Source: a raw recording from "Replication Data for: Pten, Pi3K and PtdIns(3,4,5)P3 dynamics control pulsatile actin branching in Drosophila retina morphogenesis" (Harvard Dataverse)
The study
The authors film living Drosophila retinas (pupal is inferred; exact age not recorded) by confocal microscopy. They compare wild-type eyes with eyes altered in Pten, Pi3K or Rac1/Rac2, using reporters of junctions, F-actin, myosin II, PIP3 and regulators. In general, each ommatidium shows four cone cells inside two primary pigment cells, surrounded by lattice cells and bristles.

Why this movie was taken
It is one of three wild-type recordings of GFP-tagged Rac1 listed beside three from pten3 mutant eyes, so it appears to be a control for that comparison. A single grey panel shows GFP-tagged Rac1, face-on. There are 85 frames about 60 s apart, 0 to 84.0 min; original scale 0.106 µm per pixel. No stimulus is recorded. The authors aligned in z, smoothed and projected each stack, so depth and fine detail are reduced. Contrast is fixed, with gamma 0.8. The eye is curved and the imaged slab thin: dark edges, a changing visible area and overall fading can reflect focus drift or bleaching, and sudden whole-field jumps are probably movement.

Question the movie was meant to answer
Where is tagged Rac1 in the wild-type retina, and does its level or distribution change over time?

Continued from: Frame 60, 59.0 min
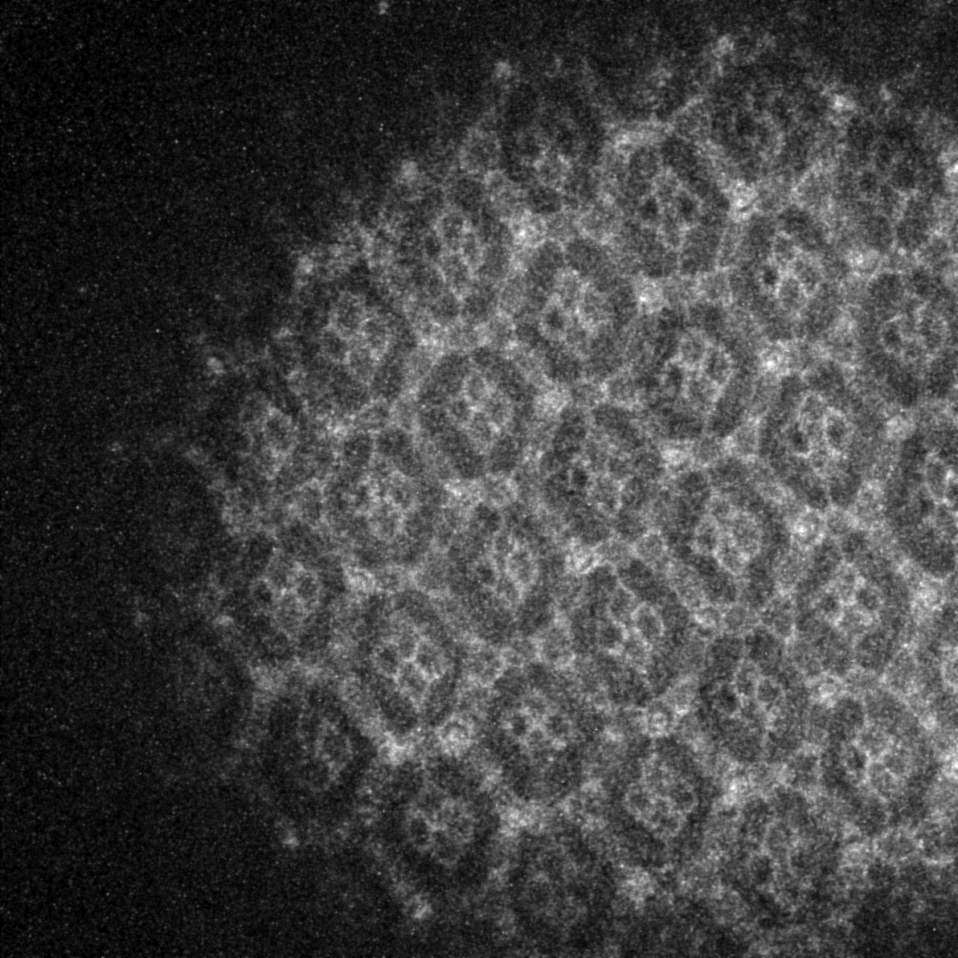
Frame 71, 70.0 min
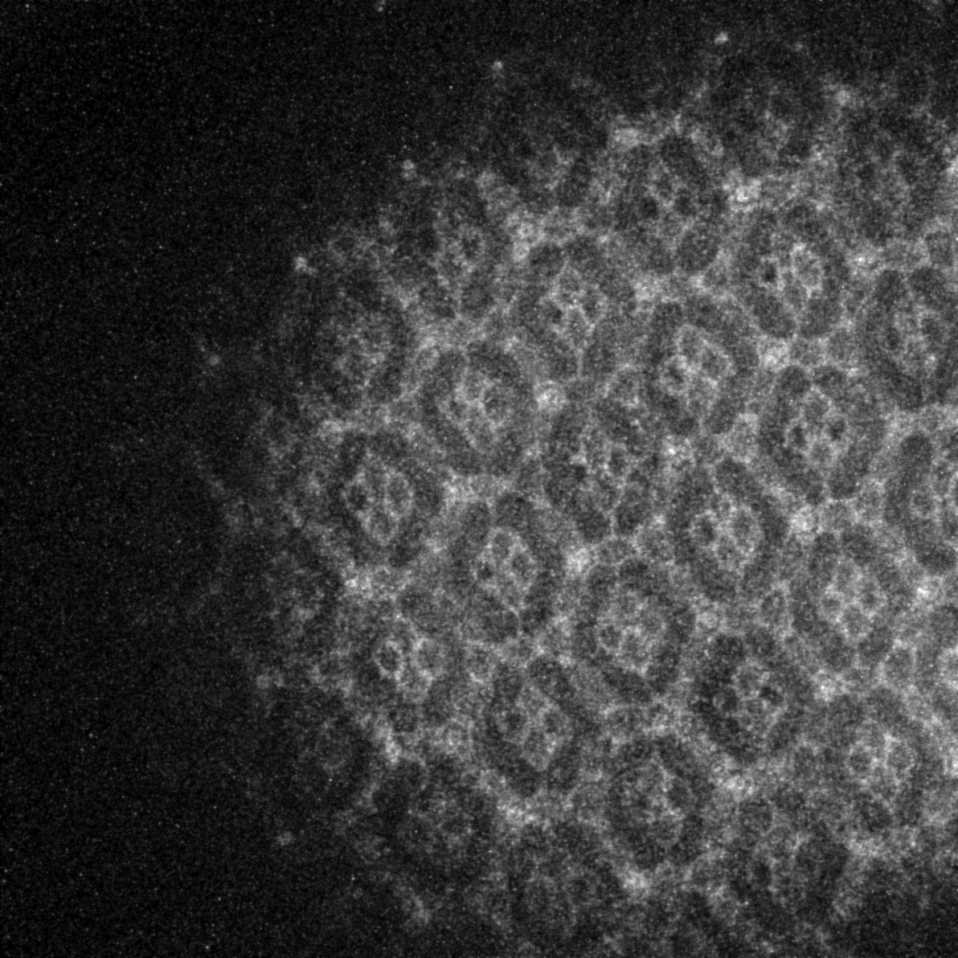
The retina keeps its cell arrangement and shows no sustained Rac1 redistribution. Ommatidia along the curved margin lose Rac1-GFP from cone, primary and lattice cells together. In one near-marginal unit, cone contacts sharpen around 63 to 64 min, then the whole unit fades. The next unit inward gains dark cone interiors by 66 min and keeps them to 70. Sharpening followed by fading, moving inward, fits a slab shifting toward the apical side of a domed epithelium better than Rac1 recruitment spreading between ommatidia.

As marginal cells fade, several lattice-corner foci remain as isolated bright points. Sensory bristles elsewhere grow shafts above the epithelium, so these are probably Rac1-containing shafts or their bases, further supporting the bristle reading. Crisp cone contacts therefore probably mark the level nearest the apical surface.

In the interior, primary cells remain lowest in Rac1 and lattice corners highest. No contact shows a pulse distinguishable from these depth changes.

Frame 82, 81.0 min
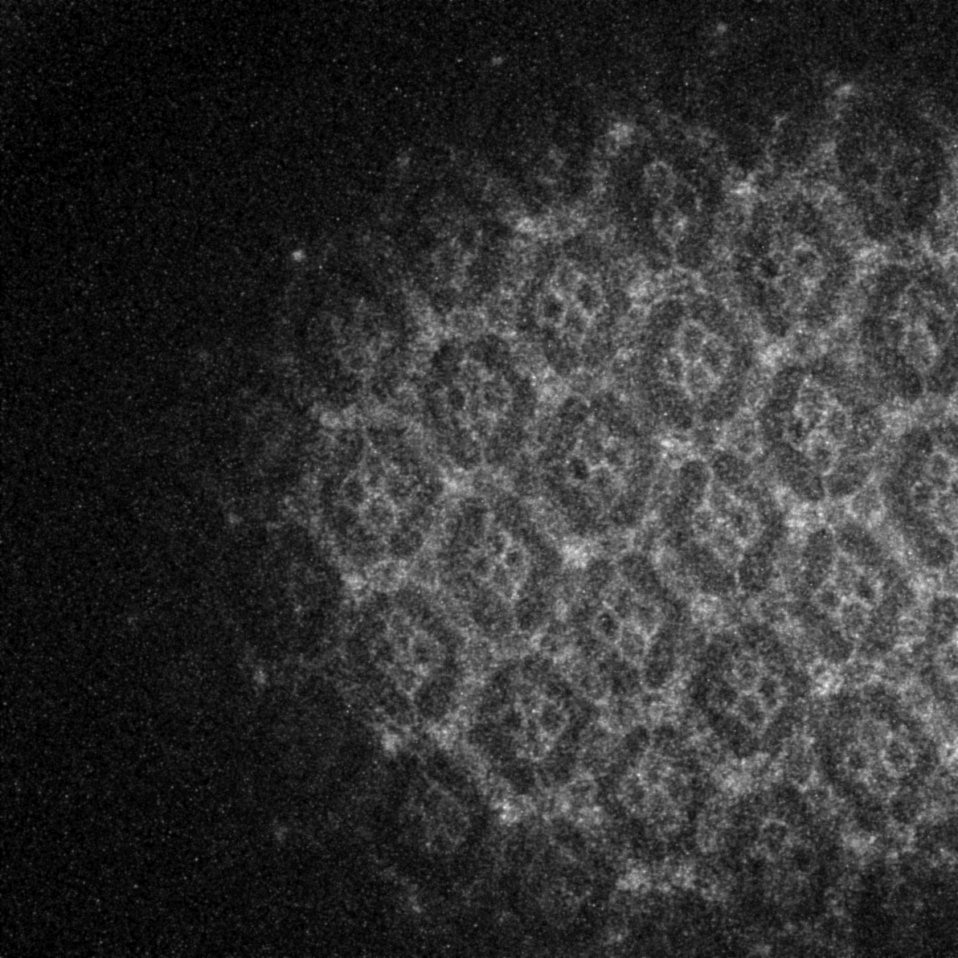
The retina keeps its cell arrangement, and its cell types keep their relative Rac1 levels. Interior ommatidia hold the same four cone cells within paired primary cells, and no neighbour exchange is visible. Rac1-GFP remains lowest in primary cells and strongest at lattice corners.

Signal falls across cell types, most at the upper margin from about 77 min, where even several isolated bristle points dim. Changing depth plus some bleaching explains this shared loss better than Rac1 turnover. Lattice cells remain hazy, with few separate outlines.

Cone clusters still flicker individually: one upper ommatidium has a markedly dark cone interior at 79 min that weakens by 81, and a unit near the lower margin has crisp cone contacts at 70 min but grainier ones at 81. These are brief changes around a steady pattern, because averaged over a few minutes the same flanking cone cell stays darkest in almost every interior cluster. A single crisp or grainy minute therefore says little about depth, whereas darkening shared by many clusters as the margin retreats still points to a more apical level. No lasting Rac1 change emerges, though brief local pulses could be missed.

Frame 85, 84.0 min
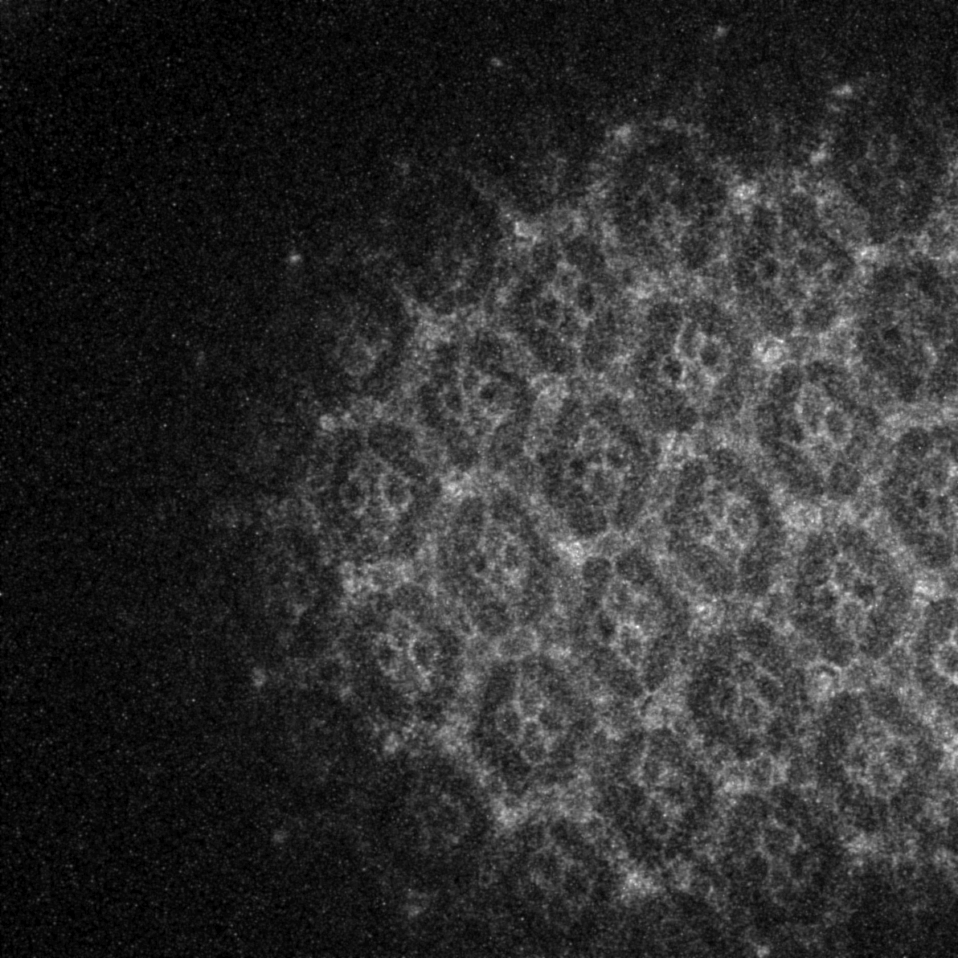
The retina ends the recording with its cell arrangement and Rac1 distribution intact. Cone cells stay in fours within the same primary pairs, and Rac1-GFP remains lowest in primary cells, higher along cone contacts and in the lattice, and strongest at lattice corners.

Cone contacts still change within a minute and out of step. One interior ommatidium gains sharply bounded, dark cone interiors by 84 min, while its neighbour is clearest at 83 and softer a minute later. Two lattice-corner foci look ring-like at 84, again fitting a bristle cell wrapped by others. These changes are no larger than earlier flicker, so depth and noise remain the likelier causes, though rapid local Rac1 exchange is possible.

Over 84 minutes, interior signal falls to about a third, yet cone clusters stay about 1.5 times and the lattice 1.4 to 1.5 times as bright as primary cells, so the differences between cell types are stable. Only the corner foci rise relative to primary cells, from about 1.9 to 2.3 times, mostly at the 37 min shift, which fits bristle cells reaching above the epithelium better than Rac1 gain. The fall came in steps and drifts separated by level stretches, so depth probably contributed much of it, but bleaching cannot be excluded. Since the tag reports total Rac1, pulses of Rac1 activity at lattice contacts could still occur unseen.

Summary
The pupal retina is a settled epithelium throughout: four cone cells sit within two primary pigment cells, and lattice cells and bristle groups fill the spaces between ommatidia. Rac1 can promote branched actin assembly when active, and work elsewhere describes pulsing lattice contacts (PMC12848579). Here cells share tagged Rac1 unequally. Primary cells hold least, cone clusters and lattice cells about 1.4 to 1.5 times as much, and foci at lattice corners, probably bristle cells, about twice as much. That order holds from 0 to 84 min, with no neighbour exchange I could follow.

Marginal ommatidia lose signal in all cell types together, abruptly at 17 and 37 min and gradually later. At each step cone interiors darken and the lattice becomes hazier. The 17 min change reverses by about 30 min; the 37 min change does not. This probably reflects sampling nearer the apical surface of the domed eye: another wild-type eye shows hazy cone clusters and outlined lattice at its centre, and crisp, dark cone interiors near its margin, within one frame. Interior signal falls to about a third, but stays nearly level from 17 to 36 and 48 to 59 min, so depth probably contributes much of the loss beside bleaching. No Rac1 pulse could be separated from these effects.

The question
The movie answers this partly. It is fairly clear about distribution: primary cells are lowest in all, or all but one, of the 21 interior ommatidia followed, cone clusters and lattice cells higher, and lattice corners strongest. Lattice borders are well resolved only before 37 min. Apposed membranes and projection may exaggerate contact enrichment. The ratios between primary, cone and lattice cells hardly change, so I saw no sustained redistribution between them. Whether the absolute level changes remains unanswered, because fading affects all cell types and the 17 and 37 min shifts change what is sampled. Brief pulses and Rac1 activity are also unresolved, and a control movie says nothing about pten3 eyes.

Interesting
1. After 37 min, the same flanking cone cell is darkest in nearly every interior cluster (17 to 20 of 21), the opposite flanking cell is next, and the two at the seams between primary cells are brightest. These flanking cells are probably the anterior and posterior cone cells. They may contain an organelle that excludes Rac1, or differ in apical shape; tissue tilt could exaggerate one side. I am confident of the pattern here, not its cause, and it was not obvious in the averaged cluster of a second wild-type eye. Full z-stacks with a membrane marker and a cytosolic fluorophore would separate these.

2. Primary cells stay dimmer than lattice cells at every depth sampled. They may contain less Rac1 per volume, perhaps reflecting less need for protrusive actin, or have less cytoplasm in the slab. I am confident of the contrast, not its cause. Normalising endogenously tagged Rac1 to cytosolic and membrane markers would test it.

3. Lattice-corner foci form rings, lose least signal at the 37 min shift, and persist as isolated points beyond faded ommatidia. Bristle cells may concentrate Rac1 for shaft growth. I am fairly confident they are bristle-related and unsure of function. Bristle and actin markers, then Rac loss in bristle cells alone, would test this.

